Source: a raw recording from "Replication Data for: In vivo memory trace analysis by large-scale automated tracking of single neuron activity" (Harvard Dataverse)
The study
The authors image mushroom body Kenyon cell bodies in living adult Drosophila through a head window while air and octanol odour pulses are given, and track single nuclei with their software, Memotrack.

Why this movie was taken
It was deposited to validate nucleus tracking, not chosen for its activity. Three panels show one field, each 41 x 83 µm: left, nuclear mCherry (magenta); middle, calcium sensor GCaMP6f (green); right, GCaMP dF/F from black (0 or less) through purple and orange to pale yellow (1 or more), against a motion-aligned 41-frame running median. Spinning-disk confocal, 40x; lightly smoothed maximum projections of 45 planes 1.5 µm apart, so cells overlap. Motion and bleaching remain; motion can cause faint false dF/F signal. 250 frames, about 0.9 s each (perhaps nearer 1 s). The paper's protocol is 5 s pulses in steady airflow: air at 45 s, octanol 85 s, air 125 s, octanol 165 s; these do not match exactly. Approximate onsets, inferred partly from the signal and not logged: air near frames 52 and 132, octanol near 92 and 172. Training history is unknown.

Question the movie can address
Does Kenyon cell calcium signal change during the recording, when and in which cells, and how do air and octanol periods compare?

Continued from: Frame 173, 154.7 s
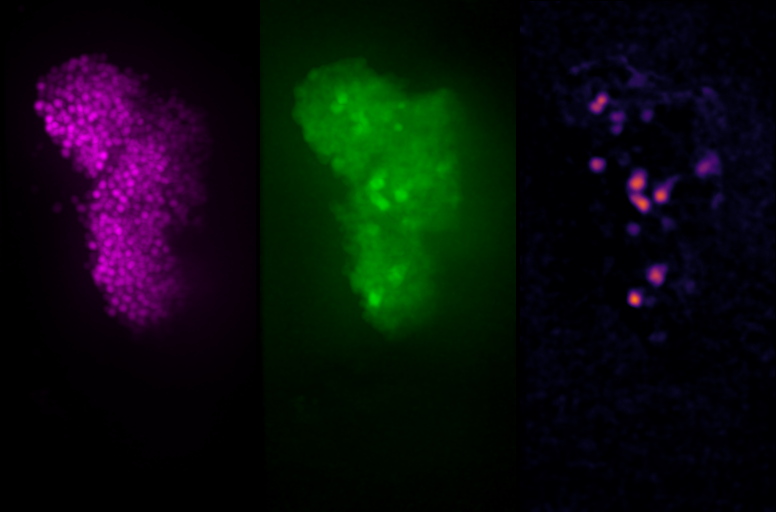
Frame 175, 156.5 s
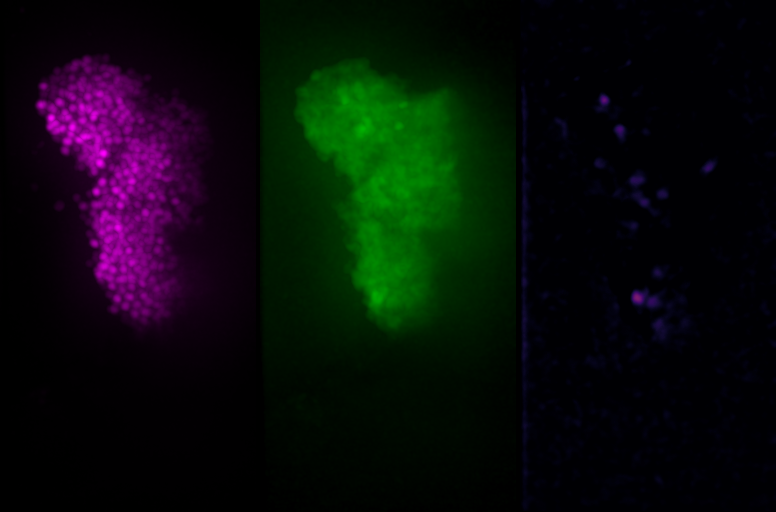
The octanol-recruited Kenyon cells are returning quickly toward rest, within about 3 s of lighting up. Over two frames the same scattered somata lose on average about two-thirds of the dF/F they had at 154.7 s, and the central group, among the brightest then, has merged back into the even GCaMP background by 156.5 s. This steep fall suggests that most cells have largely stopped spiking and are clearing calcium, on about the same schedule as after the first burst. If the pulse is 5 s long, the cells have again quieted before it ends.

The smaller soma near the lower margin again outlasts most others and is now the strongest, as in the first burst. This repeat makes a property of that cell, such as prolonged spiking or slower clearance, more likely than chance. One soma in the upper cluster also fades slowly, beside a first-frame responder that has already gone quiet. A faint spot beside the lower soma strengthens slightly at 155.6 s, then weakens. It sits on a cell that responded in the first burst and mCherry does not rise with it, so a small, late response is likely, although the nuclei are also shifting by about 0.3 µm.

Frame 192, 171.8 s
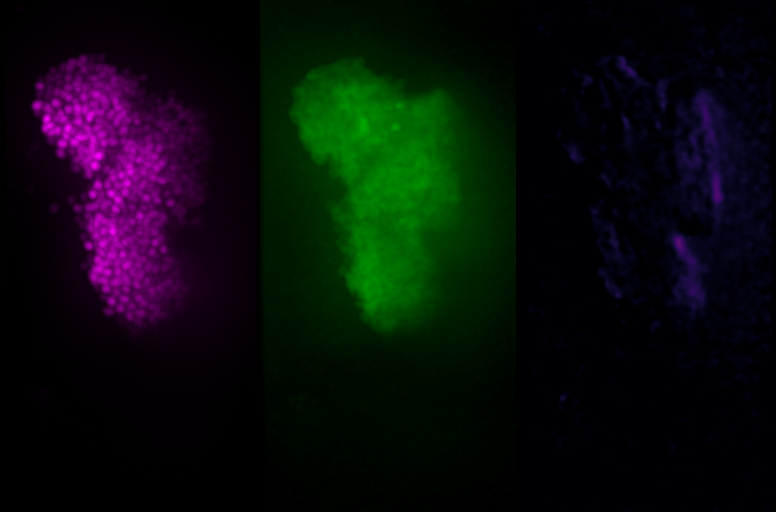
The Kenyon cells recruited by the second octanol pulse complete their return to rest. Most scattered somata are weak by 159.2 s and near zero by 161.9 s, while the slow soma near the lower margin lingers as a faint trace at 163.7 s, about 10 s after the burst. That repeats the first recovery. No new set lights up around 159 s, when a 5 s pulse might end, so again there is no sign of an off response.

A spot near the lower margin reaches moderate dF/F at 166.4 s and is gone by 169.1 s. It sits slightly off the slow soma beside a thin edge line, where signal has recurred with movement throughout, so movement is likelier than refiring.

By 171.8 s nuclei and GCaMP have slid together by about 0.8 µm, slightly more in the lower cluster, where faint nuclei appear along the flank. The flank bands and haze are as strong as such a slide predicts, so they probably reflect motion. The brain now sits within about 0.1 µm of where it was at 152.9 s, yet the haze beyond the flank is less than a third as strong. Position alone therefore does not explain that earlier signal, which supports a real calcium rise then.

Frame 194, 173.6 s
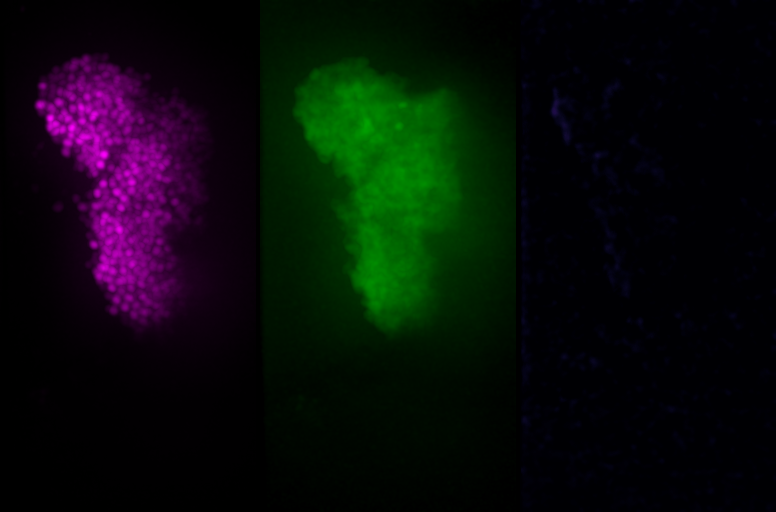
The Kenyon cells stay at rest as the brain slides back, and the flank signal seen at 171.8 s ends without any somata firing. The flank bands and haze fade by about half by 172.7 s and are gone by 173.6 s. The mCherry nuclei and GCaMP move back together in step with this, about half of a 0.7 µm return in the first frame and the rest in the second, and the faint nuclei beside the lower cluster have largely disappeared. A weak rim now traces the opposite flank, as expected when the direction of movement reverses, so displaced tissue explains the signal well.

This haze was not followed by a scattered burst, unlike those at 81.0 and 152.9 s, and it differs from them in kind: it follows the brain's position, and mCherry brightened with it, whereas those two far exceeded what movement produces. Flank haze alone is therefore not a sign of incoming odour drive; the calyx reading rests on that excess and on its timing before the two octanol bursts.

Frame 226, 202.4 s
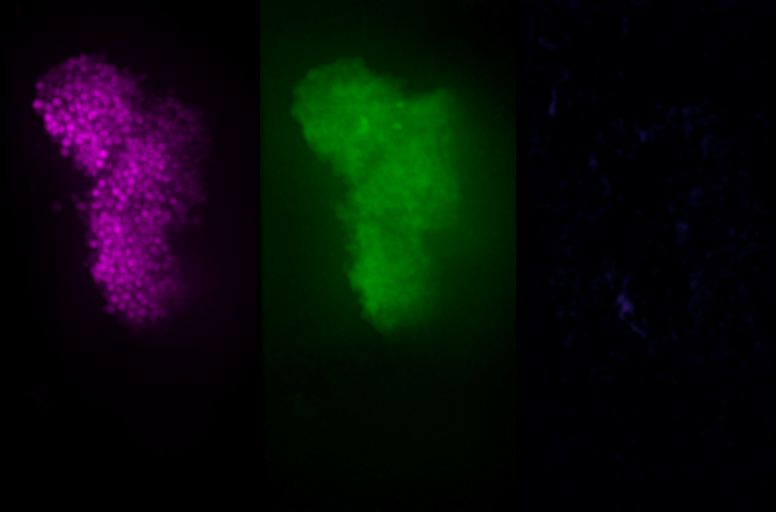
The Kenyon cell population remains at rest through this stretch, 20 to 49 s after its second octanol burst. No scattered set of somata lights up. The cell bodies therefore show no delayed or rebound activity after octanol beyond what a single cell or very weak firing might hide.

One round soma-sized spot on the upper flank appears at 174.6 s without a rise in mCherry, at the place that brightened at 125.1 s. The same cell may have fired again briefly on its own. The other recurring spot, on the lower flank, is weak at 188.0 s, fainter at 192.5 s, absent at 197.9 s and back at 202.4 s. Thin lines trace the margin beside it, and between the last two times nuclei and GCaMP have slid together by about 0.8 µm, so movement is likelier there.

At 192.5 s haze appears on both flanks and is gone by 197.9 s without a burst, again as movement produces.

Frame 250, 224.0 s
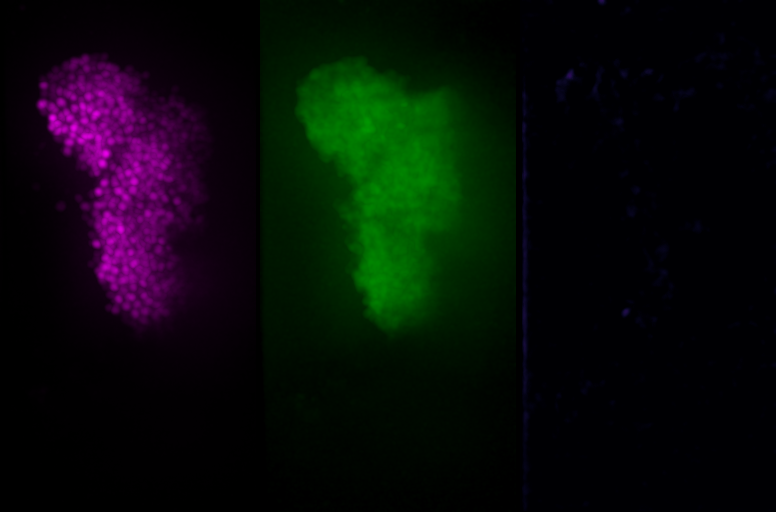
The Kenyon cell population ends the recording at rest, about 70 s after its second octanol burst. No scattered set of somata rises together. One round, soma-sized spot inside the mid-cluster reaches weak dF/F around 220.4 s and is gone by 224.0 s. Its mCherry brightens by about as much as its GCaMP, so a shift of tissue in depth explains it better than firing.

Haze and bands on the flank at 213.2 and 220.4 s again precede no burst and follow the brain's position, and by 224.0 s nuclei and GCaMP have slid together by over half a micron. The two remaining bright upper somata stay faintly distinct. They have dimmed gradually rather than suddenly, to about half their early brightness or less, while the tissue around them lost about a fifth. Slowly falling calcium or local bleaching could do this.

Across the recording, then, octanol periods twice brought sparse recruitment that decayed within about 10 s. Each estimated air onset brought a much smaller, briefer rise, mostly in cells that octanol also drove.

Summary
Kenyon cells recode odours sparsely. From other work, each samples a few projection neurons and fires only when several are active together, while APL inhibition keeps most cells silent [PMC8741211]. GCaMP6f in the cell bodies gives a slowed readout of that firing.

The population was near rest at first. At 45.9 s, the first estimated air onset, about half a dozen somata rose weakly for 2 to 3 s. At 81.9 s about two dozen scattered somata lit up within one frame, roughly eight of them reaching dF/F near 1. They faded in place, most within 6 s and the slowest by about 11 s. At 117.9 s, the second estimated air onset, about eight somata rose briefly, the strongest to dF/F near 0.4. At 153.8 s about twenty scattered somata lit up, nearly all where the first burst had been, and the last faded about 10 s later. The population then stayed near rest to the end.

Both large bursts began to decay within about a second, suggesting adapting input and inhibition, although valve times were not logged. Brain movements of up to about 1 µm produced much of the other dF/F signal. A few single somata fired apart from these events.

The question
The movie answers this largely. Calcium changes four times, 36 s apart, in scattered minorities of somata. The two estimated octanol onsets bring strong bursts in largely the same cells (154.7 s above shows the second just past its peak). The two estimated air onsets bring weak, brief rises, roughly 4 and 11% of the first octanol burst in those cells, and mostly in the octanol cells themselves. mCherry does not brighten with the responding somata, so movement is not the cause.

The stimulus link is not independent proof, because the estimated onsets came partly from this signal. Airflow itself can drive Kenyon cells in other work [PMC2603598], but traces of octanol in the air line could do the same here. With two pulses per stimulus, no valve log and overlapping cells, the movie cannot give latency or the exact responding fraction, nor show any effect of training.

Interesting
1. The air cells are almost all octanol cells, and the rise was stronger at the second air onset, after an octanol pulse. This could be a shared airflow input or octanol contamination. I am confident of the overlap, not of the cause. Air pulses through a clean line, a second odour and flies with fixed antennae would decide.

2. One soma near the lower margin responded in both bursts and outlasted its brighter neighbour each time. Its spiking may last longer, or its calcium may clear more slowly. I am confident of the repeat, less of the cause. Tracking its nucleus over many pulses, marking its subtype and recording its voltage would test this.

3. A haze beside the cluster preceded each octanol burst by one frame, at 81.0 and 152.9 s. Similar haze elsewhere followed brain movement, but these two far exceeded it, and no comparable haze preceded the air rises. It could be calyx calcium, rising with projection neuron input. I am confident that it is not movement, only moderately that it is calyx; the order of imaged planes could also make it seem early. Fast single-plane imaging of an identified calyx, with a logged valve, would decide.

